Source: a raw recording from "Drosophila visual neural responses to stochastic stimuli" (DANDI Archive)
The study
The authors alter ion channel expression in single cell types of the fly's motion-detection circuit, image neurons by two-photon microscopy while living flies view visual stimuli, and ask how the timing of excitatory and inhibitory inputs relates to speed tuning. T4 (light edges) and T5 (dark edges) are the direction-selective cells.

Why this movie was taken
It is one recording of many, collected to compare T4/T5 responses between manipulated and control flies. By its label this female is a genetic control: slo overexpression transgene with no target cell type. T4 and T5 carry GCaMP6f (brighter when calcium rises; 930 nm excitation). Left: fluorescence at fixed contrast. Right: dF/F against each pixel's 25th percentile in the clip, -26.6% (black) to +353.7% (white), dim pixels damped. The clip covers 0 to 59.69 s, the first 780 of 12762 raw frames, 4 averaged per frame (about 0.31 s), so faster events are blurred; times assume 13 Hz (a series header says 3 Hz). The session included sine-wave gratings, but what was shown in this clip is not stored. Horizontal stripes or uniform flicker are probably stray stimulus light. Frames appear already motion-corrected, which can leave black margins and jumps; bleaching is uncorrected. No scale; orientation may be rotated or mirrored. The clip was not chosen for its content.

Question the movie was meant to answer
How does calcium in T4 and T5 neurons of this control fly change over time during a visual stimulation session, and where in the field?

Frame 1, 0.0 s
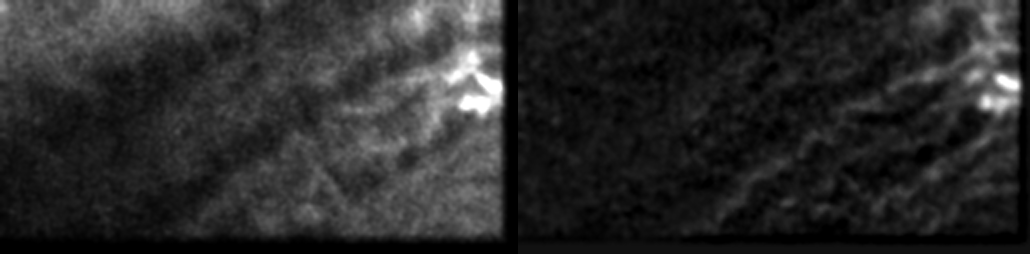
T4 and T5 neurons compute the direction of visual motion. In known anatomy, T4 dendrites collect light-edge signals in medulla layer 10 and T5 dendrites collect dark-edge signals in lobula layer 1. Both send axons to four lobula plate layers, each preferring one of four directions. Excitatory and inhibitory inputs, offset in space and time, let motion one way depolarise a cell more than motion the other way. Voltage-gated channels then admit calcium, which GCaMP6f reports after a delay. Slo is a calcium-activated potassium channel that helps repolarise neurons, but with no target cell type this fly should have normal channel levels, providing a baseline for response timing and speed tuning.

At the outset, calcium is already high in a small cluster of compact processes at one edge of the field, well above their own low level in the clip, and in a smaller group just beside it, in the neighbouring band of tissue. These are probably axon terminals or swollen neurites. The thin bright lines along tissue boundaries elsewhere come from displacement rather than calcium, and the diffuse, resting-fluorescent tissue farther away stays near baseline, so GCaMP is present there without comparable activity. Activity is therefore local, but one frame cannot separate a visual response from spontaneous activity. T4 and T5 cannot be told apart here.

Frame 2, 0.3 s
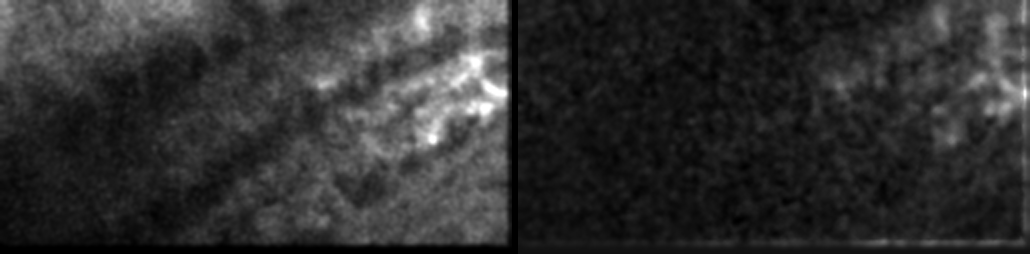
Calcium activity spreads through neighbouring T4/T5 processes within about 0.3 s, while the strongly active cluster at the border stays high. The cluster's compact processes look much dimmer in dF/F, but the field jumped between these moments and left a bright rim along the border; once the displacement is allowed for, their elevation has fallen only slightly, from about 1.4 to 1.2 in dF/F. Its cells have therefore probably not lost their drive yet.

Several small varicosities away from the cluster are newly elevated. One site deeper in the same band climbs from near baseline to about 0.7, others in the band across the dark gap rise to about 0.5, and the group already active there brightens further. These rises remain when displacement is allowed for, so they are better explained by other T4/T5 terminals becoming active than by the same tissue sampled at a slightly different position. A moving pattern reaching adjacent receptive fields could recruit them, but so could spontaneous activity. Tissue farther away stays at baseline, so activity remains local.

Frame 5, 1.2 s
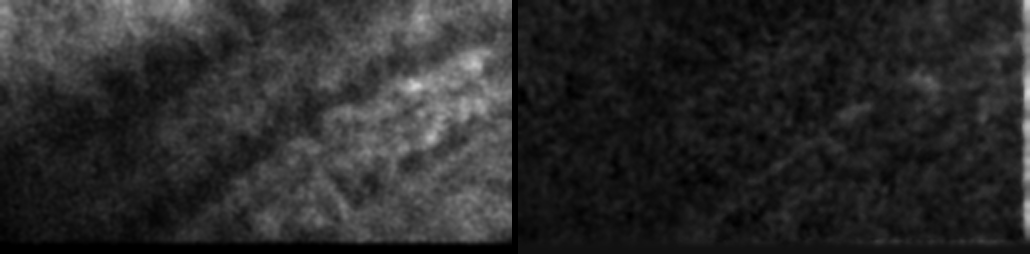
Calcium in the active T4/T5 processes falls and by 1.2 s most are approaching their low level, so their drive has probably weakened or ended. The fall is staggered: the processes nearest the border lose about half their elevation by 0.6 s, while a compact varicosity deeper in the same band peaks at 0.6 s and then fades in place. Because that varicosity holds its position and the decline persists when tissue displacement is allowed for, this is a real calcium decline, although focus drift could still contribute.

A compact varicosity farther inward, in the band across the dark gap, is also highest at 0.6 s, with a rise as large as the one in the active band, and has mostly subsided by 1.2 s. One small site along the active band's edge remains mildly elevated at 1.2 s. Border terminals falling while inner ones peak would fit neighbouring receptive fields driven in turn, but so few sites do not establish a travelling response. The faint line along the tissue boundary probably reflects residual movement. Diffuse tissue elsewhere stays at baseline, so the decline is local rather than a field-wide loss of signal.

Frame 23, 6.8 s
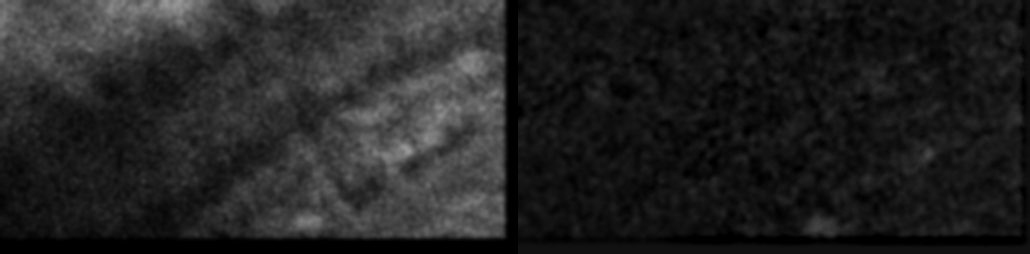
Two volleys of local calcium entry, separated by isolated flashes, pass through these T4/T5 processes before they fall silent. A cluster in the band across the dark gap lights up at 1.5 s and fades over the next second. As it fades, one compact varicosity in the active band and one across the gap rise together to a sharp peak at 2.5 s, then decay over about a second. A border process follows weakly at 2.8 s, and a small site near the lower edge at 3.7 s. At 4.0 s larger clusters in both bands brighten, the border end of the active band following at 4.3 s. All are near baseline at 4.9 s, a fall compatible with GCaMP6f decay once drive ends and calcium is cleared.

Both bands keep their outlines while only parts of each brighten, which favours real calcium entry over displacement. If they are different lobula plate layers, which this view cannot confirm, cells viewing nearby points could have been driven in turn by a moving pattern. Spontaneous activity remains possible.

Apart from a faint transient on the active band's far edge at 5.5 s, most processes stay low to 6.8 s. A compact site at the field's lower edge is then weakly elevated; it is too weak and brief to interpret.

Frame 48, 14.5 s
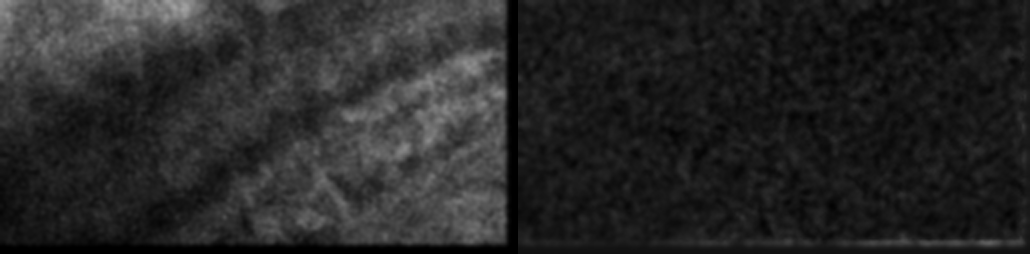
T4/T5 processes go through another bout of calcium activity, with different parts of the tissue active in succession and one cluster active repeatedly. At 7.7 s calcium is high in a cluster at the field's lower edge; by 8.0 s it has passed its peak, while a patch across the dark gap and the active band's edge near the border rise. A beaded stretch farther along that edge peaks at 8.3 s. These have largely faded by 9.2 s, when a compact cluster at the border becomes active. It fades by 10.5 s, returns much more strongly at 11.1 to 11.4 s, dips by 12.0 s, rises a third time at 12.3 s and declines to low levels by about 14 s.

Because lobula plate terminals are retinotopic, a moving pattern could drive neighbouring cells in turn, and a grating could drive the same cells repeatedly. The three rises of the border cluster, 1 to 2 s apart, fit repeated drive, although spontaneous activity remains possible. The tissue shifts strongly around 11 to 13 s and draws thin lines along its boundaries, but the cluster's rises persist when this is allowed for.

The lower site flagged at 6.8 s rises for only about 0.3 s and is active again during the bout. By 14.5 s all processes are quiet.

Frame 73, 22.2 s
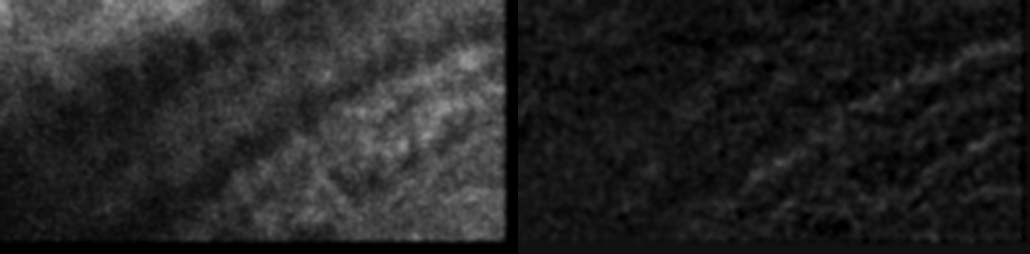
The T4/T5 processes stay close to their low calcium level for almost 8 s, the longest quiet stretch so far, so the earlier bouts were discrete episodes rather than continuous firing-up of the same terminals. In other work motion against the preferred direction is actively suppressed in these cells (PMC5582866), so a pause between stimuli or an ineffective pattern would explain the silence, but the stimulus here is unknown. The silence has two faint interruptions in the band across the dark gap. A diffuse patch rises at 16.9 s, holds to 17.2 s and fades by about 18 s, and a thin curved process beside it lights up at 20.0 s and fades within about 0.5 s. Both remain when displacement is allowed for, so a few cells there probably admitted a little calcium.

From 20.9 to 22.2 s, thin lines of weak elevation strengthen along several edges of the active band at once. Tissue displacement is the cause rather than calcium entry: the lines follow anatomical boundaries, disappear when the shift is allowed for, and no compact varicosity lights up as in earlier bouts.

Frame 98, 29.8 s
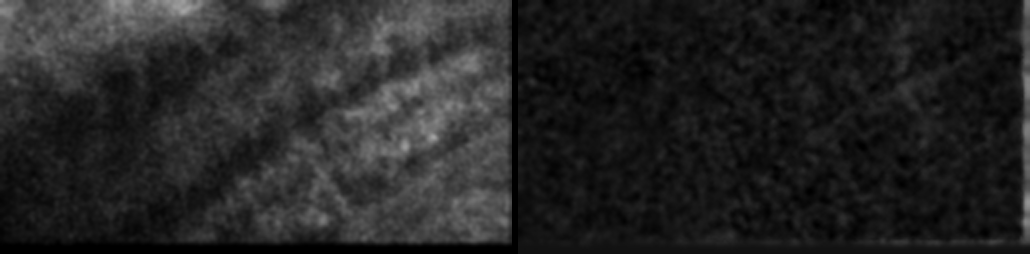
T4/T5 processes remain close to their low calcium level, extending the near-silence to about 15 s. The active band and the thin process crossing it are still recognisable in resting fluorescence, so the silence reflects little calcium entry rather than tissue lost from view. Without strong motion drive, these cells probably stay too hyperpolarised to open many voltage-gated calcium channels. No compact varicosity brightens clearly at any moment in this stretch.

The lines along the band's edges weaken at 23.4 s, are strongest at 24.6 to 24.9 s and vanish by 25.8 s, just as the field's margin jumps back. They brighten together, flanked by darkened strips, which strengthens the earlier reading of tissue displacement rather than calcium.

At 29.5 to 29.8 s, a faint, diffuse elevation appears across the dark gap and along its border with the active band. It could be the start of renewed activity, but it is barely above the background fluctuation.

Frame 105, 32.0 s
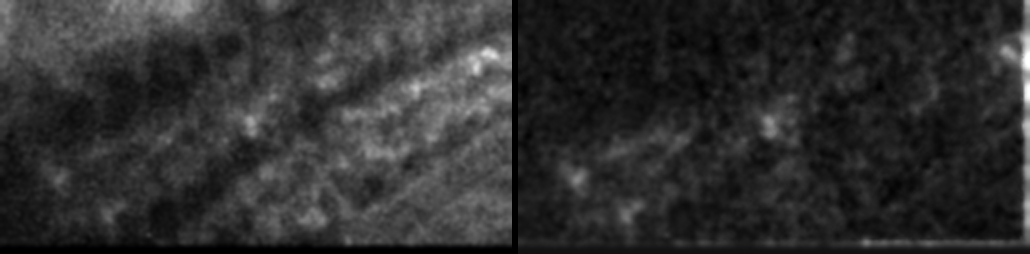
T4/T5 processes end roughly 17 s of near-silence with calcium rising at several scattered sites. The first is a compact varicosity at the far, dim end of the band across the dark gap: elevated at 30.8 s, clear at 31.4 s, weaker at 31.7 s and bright again at 32.0 s. It holds its position while tissue edges flicker with displacement, so calcium entry is likely. By 32.0 s a second varicosity nearby, a thin streak, a compact site farther along that band and a cluster in the active band near the border have joined it.

Near-simultaneous activity at separated sites would fit a pattern covering much of the visual field and driving cells with different receptive fields, but spontaneous activity cannot be excluded. The tissue also looks sharper at 32.0 s than at 31.7 s, so refocusing may exaggerate how abruptly the rise occurs. The faint elevation at 29.8 s disappeared by 30.5 s, so it was probably not the start of this bout.

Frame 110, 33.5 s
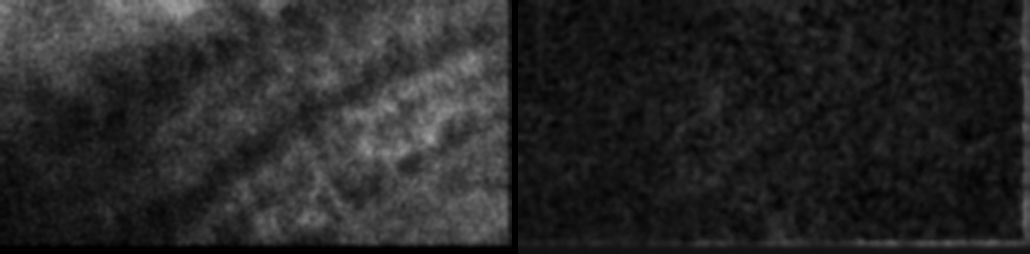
The T4/T5 processes reach the broadest calcium rise so far, then return to baseline within about 1 s. At 32.3 s, calcium is high in a row of varicosities along the band across the dark gap and in an elongated stretch of the active band's near edge. By 32.6 s the first row has dimmed, while the active band keeps a bright cluster and gains a compact varicosity on its far side. These fade at 32.9 s and are nearly gone by 33.2 s.

The staggered order, with the far-end varicosity already falling at 32.3 s, argues against a single flash of stray light or a uniform shift. Cells with successive receptive fields, or in layers with different preferred directions, could have been driven in turn by a moving pattern, but spontaneous activity remains possible. The quick decline fits repolarisation and calcium clearance at GCaMP6f's decay speed. The resting texture of both bands and the thin process keeps its usual sharpness through 33.5 s, so defocus does not explain the fall.

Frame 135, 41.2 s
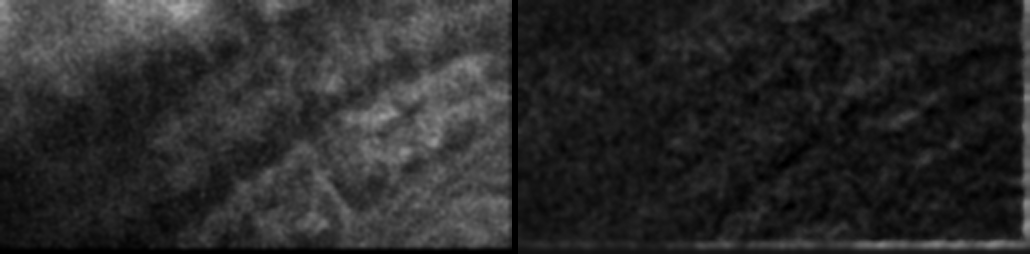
T4/T5 processes are not quite finished after the broad activation at about 32 s: a compact varicosity group on the active band's far edge brightens again at 33.8 to 34.2 s and fades by about 34.8 s. The same edge had responded late in the bout and was near baseline at 33.5 s, so its cells were probably driven a second time. It stays in place and brightens in raw fluorescence without paired dark strips, so calcium entry is likely.

The processes then stay close to their low calcium level to 41.2 s. Both bands and the thin process crossing the active band stay recognisable, so the quiet reflects little calcium entry, not lost tissue. A pause or an ineffective pattern would explain it.

A compact site on the active band's far edge looks weakly elevated at 36.0 s, and elongated streaks appear along the band at 41.2 s. Both come with paired light and dark strips along tissue boundaries, and both disappear when the displacement is allowed for, so movement, not calcium, explains them. The tissue also briefly loses and regains focus around 40.9 s.

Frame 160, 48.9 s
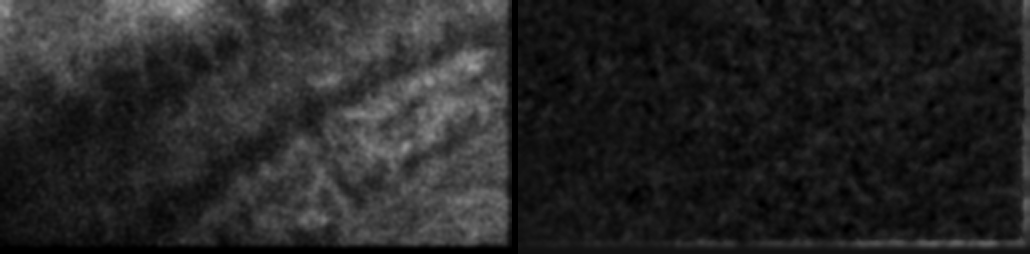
T4/T5 processes stay close to their low calcium level, so the quiet since the small far-edge response at about 34 s now exceeds 14 s, similar to the silence before the broad bout. Both bands and the thin process crossing the active band keep their resting fluorescence, so the cells remain in view but admit little calcium. Weak or non-preferred visual drive, or none, would leave them this quiet. The one interruption is faint and brief: at 46.2 s a diffuse patch in the band across the dark gap and a thin process near the border light up together for about 0.3 s, possibly a small calcium transient in a few cells.

The weak streaks along the active band at 41.2 s fade by 43.7 s, return at 44.9 s, are strong at 46.5 s and vanish by 48.9 s. At 46.5 s they run parallel along several tissue boundaries, paired with darkened strips, and no compact varicosity lights up as in the earlier bouts. They disappear when the tissue shift is allowed for, including at the brightest site on the band's far edge, so this recurrence is displacement.

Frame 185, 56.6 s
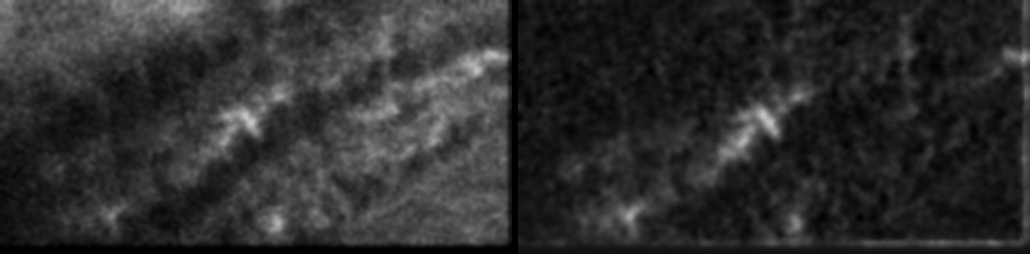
T4/T5 processes break about 22 s of near-silence, longer than the earlier silences, with a calcium rise that travels along the band across the dark gap from its far, dim end. They are still at baseline at 55.7 s. At 56.3 s two varicosities at the far end are the only sites clearly elevated, one of them the site where the bout at about 31 s began. By 56.6 s its neighbour is much brighter, and an elongated chain of varicosities farther along the band's near edge, at baseline 0.3 s before, is strongly elevated. The same sites brighten in raw fluorescence, without the paired dark strips seen during displacement, so calcium entry is the likelier cause.

The active band responds only at a compact site near the lower edge and another at the border; most of it stays quiet. If the bands are different lobula plate layers, motion favouring one direction could explain this bias, but a stimulus reaching only some receptive fields, or spontaneous activity, could too. Recruitment from the far end inward fits a moving pattern reaching successive receptive fields. A faint, thin vertical process is also elevated, though slight refocusing may contribute there.

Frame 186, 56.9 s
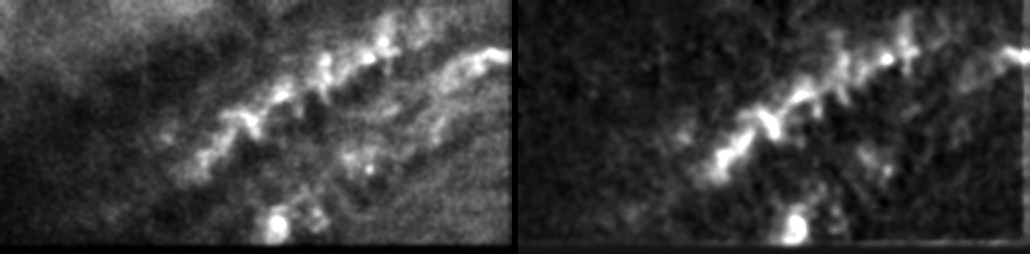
Calcium activity sweeps along the band across the dark gap, recruiting T4/T5 processes in order within about 0.3 s. The bright varicosity at its far, dim end loses about half its elevation. The central chain climbs further, and a long stretch beyond it, quiet a moment ago, lights up as beaded varicosities with short side branches. The bout at about 32 s also had the far-end site falling as the row beyond it rose. This repeat strengthens the case for a moving pattern driving retinotopically neighbouring terminals in turn, although the stimulus is unknown and spontaneous activity remains possible.

The active band joins more sparsely: its lower-edge site becomes very bright, its border site strengthens and a small cluster between them appears. The bias toward the other band persists, compatible with different direction preferences.

The thin vertical process faint at 56.6 s now brightens with adjoining varicosities, making calcium likelier there than refocusing. Opposite changes at the band's two ends argue against a uniform flash or focus shift.

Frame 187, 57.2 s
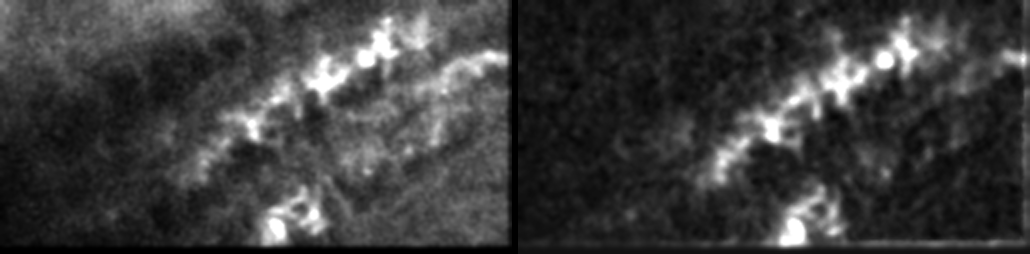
Calcium activity keeps moving along the band across the dark gap, away from its far, dim end. The first part of the central chain is already dimming, while the stretch beyond it climbs to strong elevation: its round varicosity and the branched terminals on either side brighten together, and a diffuse patch past them, weakly elevated at 56.9 s, doubles its rise. This extends the handover seen at 56.9 s and fits a moving pattern reaching successive T4/T5 receptive fields. GCaMP6f's slow decay probably keeps earlier sites lit behind the front, so the active zone looks broader than the underlying drive.

The active band shows no such simple order. A small cluster beside its very bright lower-edge site rises sharply into a ring of varicosities, while the border site and the small cluster between them weaken. Cells there may have different receptive fields or direction preferences, or be spontaneously active. The tissue looks slightly sharper, so refocusing may exaggerate the rises, but cannot easily explain simultaneous falls within each band.

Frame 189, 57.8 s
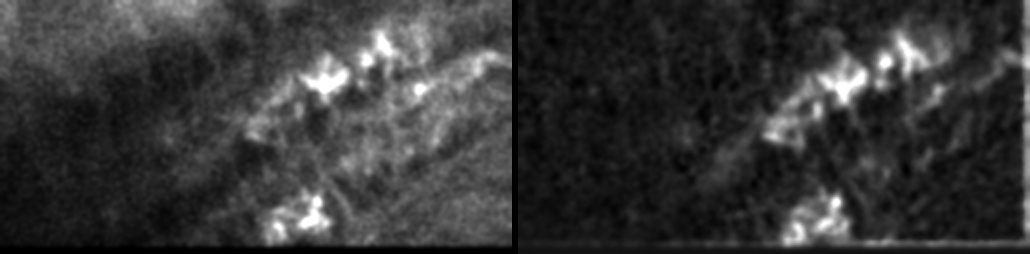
The T4/T5 processes in the band across the dark gap shut down progressively from its far, dim end, as though drive has already passed the cells there. The first part of the central chain has lost more than half its peak calcium signal by 57.5 s and about four fifths by 57.8 s. The bright varicosity next along the chain holds longer, then dims, while the branched terminal beyond stays strongly elevated. This trailing edge supports successive recruitment by a moving pattern, with repolarisation and calcium clearance following at GCaMP6f's decay speed. The order is imperfect, because the round varicosity dims slightly before the branched terminal behind it, while a small varicosity beside it is still rising. The diffuse patch ahead no longer strengthens and declines a little, so the front is probably stalling.

In the active band, the lower-edge site falls by 57.8 s as varicosities on the opposite side of its ring brighten, and a compact varicosity nearer the border appears at 57.5 s. Neighbouring cells may be taking over, though spontaneous activity remains possible. Slight refocusing could alter individual sites, but not readily this staggered decline.

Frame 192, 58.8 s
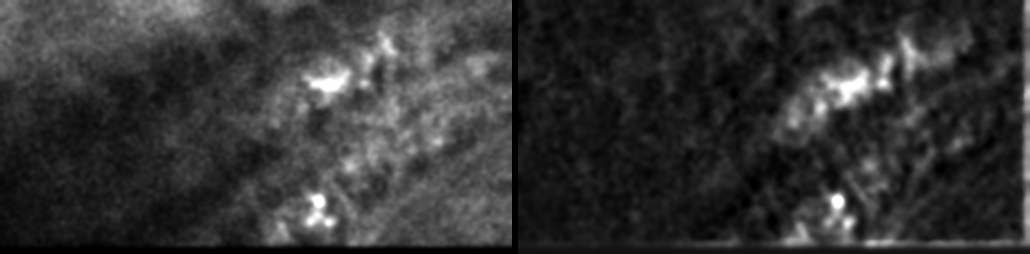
The wave of T4/T5 activity along the band across the dark gap has stalled, and calcium now persists at its centre. The large branched terminal stays strongly elevated through 58.8 s, with a slight further rise at 58.2 s, about 2 s after this stretch lit up. Chain varicosities behind it lost half their signal in about 0.3 s, and GCaMP6 signals decay at about 1 to 5 per second at 20 °C (PMC5138832), so the cell or cells at the centre are likely still being driven. That chain is now only weakly elevated, while the branched terminal ahead dims and the diffuse patch beyond remains weak.

The round varicosity also rebounds slightly at 58.2 s before fading, as a small varicosity beside it stays bright. Sustained or repeated drive, as from a grating, or fluctuating spontaneous input could produce this. The rebound is small, and the brightest sites are near the top of the recorded contrast, so it weighs little against a single slow front.

In the active band, most of the lower-edge ring subsides, but one round varicosity stays very bright. Two compact sites elsewhere light up in turn, at 58.2 and 58.5 s, and the border process fades.

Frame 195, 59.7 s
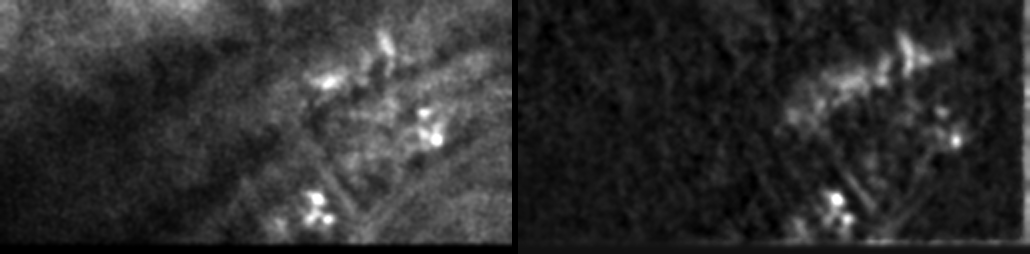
The T4/T5 cells in the band across the dark gap are losing drive in the same order as before, from the far, dim end onward. The large central terminal, which held calcium at 58.8 s, dims steadily. The small varicosity beyond it stays bright to 59.4 s and then falls, while the upright branched terminal farther along remains elevated. Activity therefore withdraws toward that terminal without clearly advancing past it, since the patch beyond stays weak. The central decline takes most of a second, slower than the shutdown at 57.5 s, so drive there probably tapers rather than stopping abruptly.

The active band shows fresh recruitment: one varicosity on its far edge brightens at 59.4 s, and by 59.7 s it is strongly elevated with neighbours that had been quiet. The lower-edge round varicosity stays very bright, implying sustained input. Opposite changes in neighbouring terminals argue against defocus, although the thin diagonal lines probably reflect displacement. A moving pattern or spontaneous activity could produce this, and the clip ends with the bout unfinished.

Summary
T4 and T5 neurons compare visual inputs offset in space and time, so motion in the preferred direction depolarises them most. Calcium then enters through voltage-gated channels, and GCaMP6f reports it with a delay. In this control fly, calcium came in local bouts separated by near-silence. Processes in both bands, active at 0 to 0.6 s, quieted by about 1.2 s. Short volleys followed at about 1.5 to 4.6 s and 7.7 to 13 s, the last with three rises of one border cluster. After about 17 s with only two faint transients, scattered varicosities in both bands rose from 31 s and subsided by about 33 s, with a small far-edge response at 34 s. About 22 s of near-silence preceded the strongest bout, which began at 56.3 s. Activity ran along the band across the dark gap from its far, dim end, stalled around a central branched terminal and withdrew in roughly that order, while separate clusters in the active band lit up. It was unfinished at 59.7 s.

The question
The movie answers this partly. It shows when and where calcium rises: in discrete bouts, confined to varicosities in two neighbouring bands, with most remaining tissue near baseline. The frames at 2.5, 11.1, 32.3, 56.9 and 59.7 s show activity; those at 14.5, 33.5 and 55.4 s show quiet, with the bands still recognisable, so silence is not lost tissue. Thin edge lines come from tissue movement. The stimulus is not stored, so bouts cannot be assigned to motion, direction or speed. A visual origin is nevertheless favoured: the dim background here rises near 8, 31 and 56 s and falls after about 21 and 47 s, as in five other flies' recordings, which fits stray light from a shared stimulus schedule, and the bouts from 8, 31 and 56 s begin near those rises. Bout timing itself matches the other flies only loosely, so spontaneous activity is not excluded. T4 cannot be separated from T5, and one control clip says nothing about slo manipulation.

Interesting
1. Ordered recruitment. The far end lit first and fell as the chain beyond it rose, at about 32 s and again at 56.3 to 56.9 s. This could be a moving edge crossing neighbouring receptive fields. Confidence is high for the order in the last bout, moderate for the earlier one, low for the cause. Mapping receptive fields, then reversing motion, should reverse the order; recording in darkness tests spontaneous activity.

2. Different participation of the bands. From 56.6 s, one band responded as a long chain, the other as isolated clusters. They may be layers with different direction preferences, or one may be incompletely sampled. Confidence is high for the difference, low for the explanation. Gratings in four directions with a layer marker would test it.

3. Persistence at the central terminal. It stayed strongly elevated for about 2 s while chain varicosities behind it halved in about 0.3 s, suggesting continued drive or slower calcium clearance. Confidence is moderate, since refocusing may contribute and the signal is near the top of the contrast range. Brief, timed edges with faster volumetric or voltage imaging would separate these.

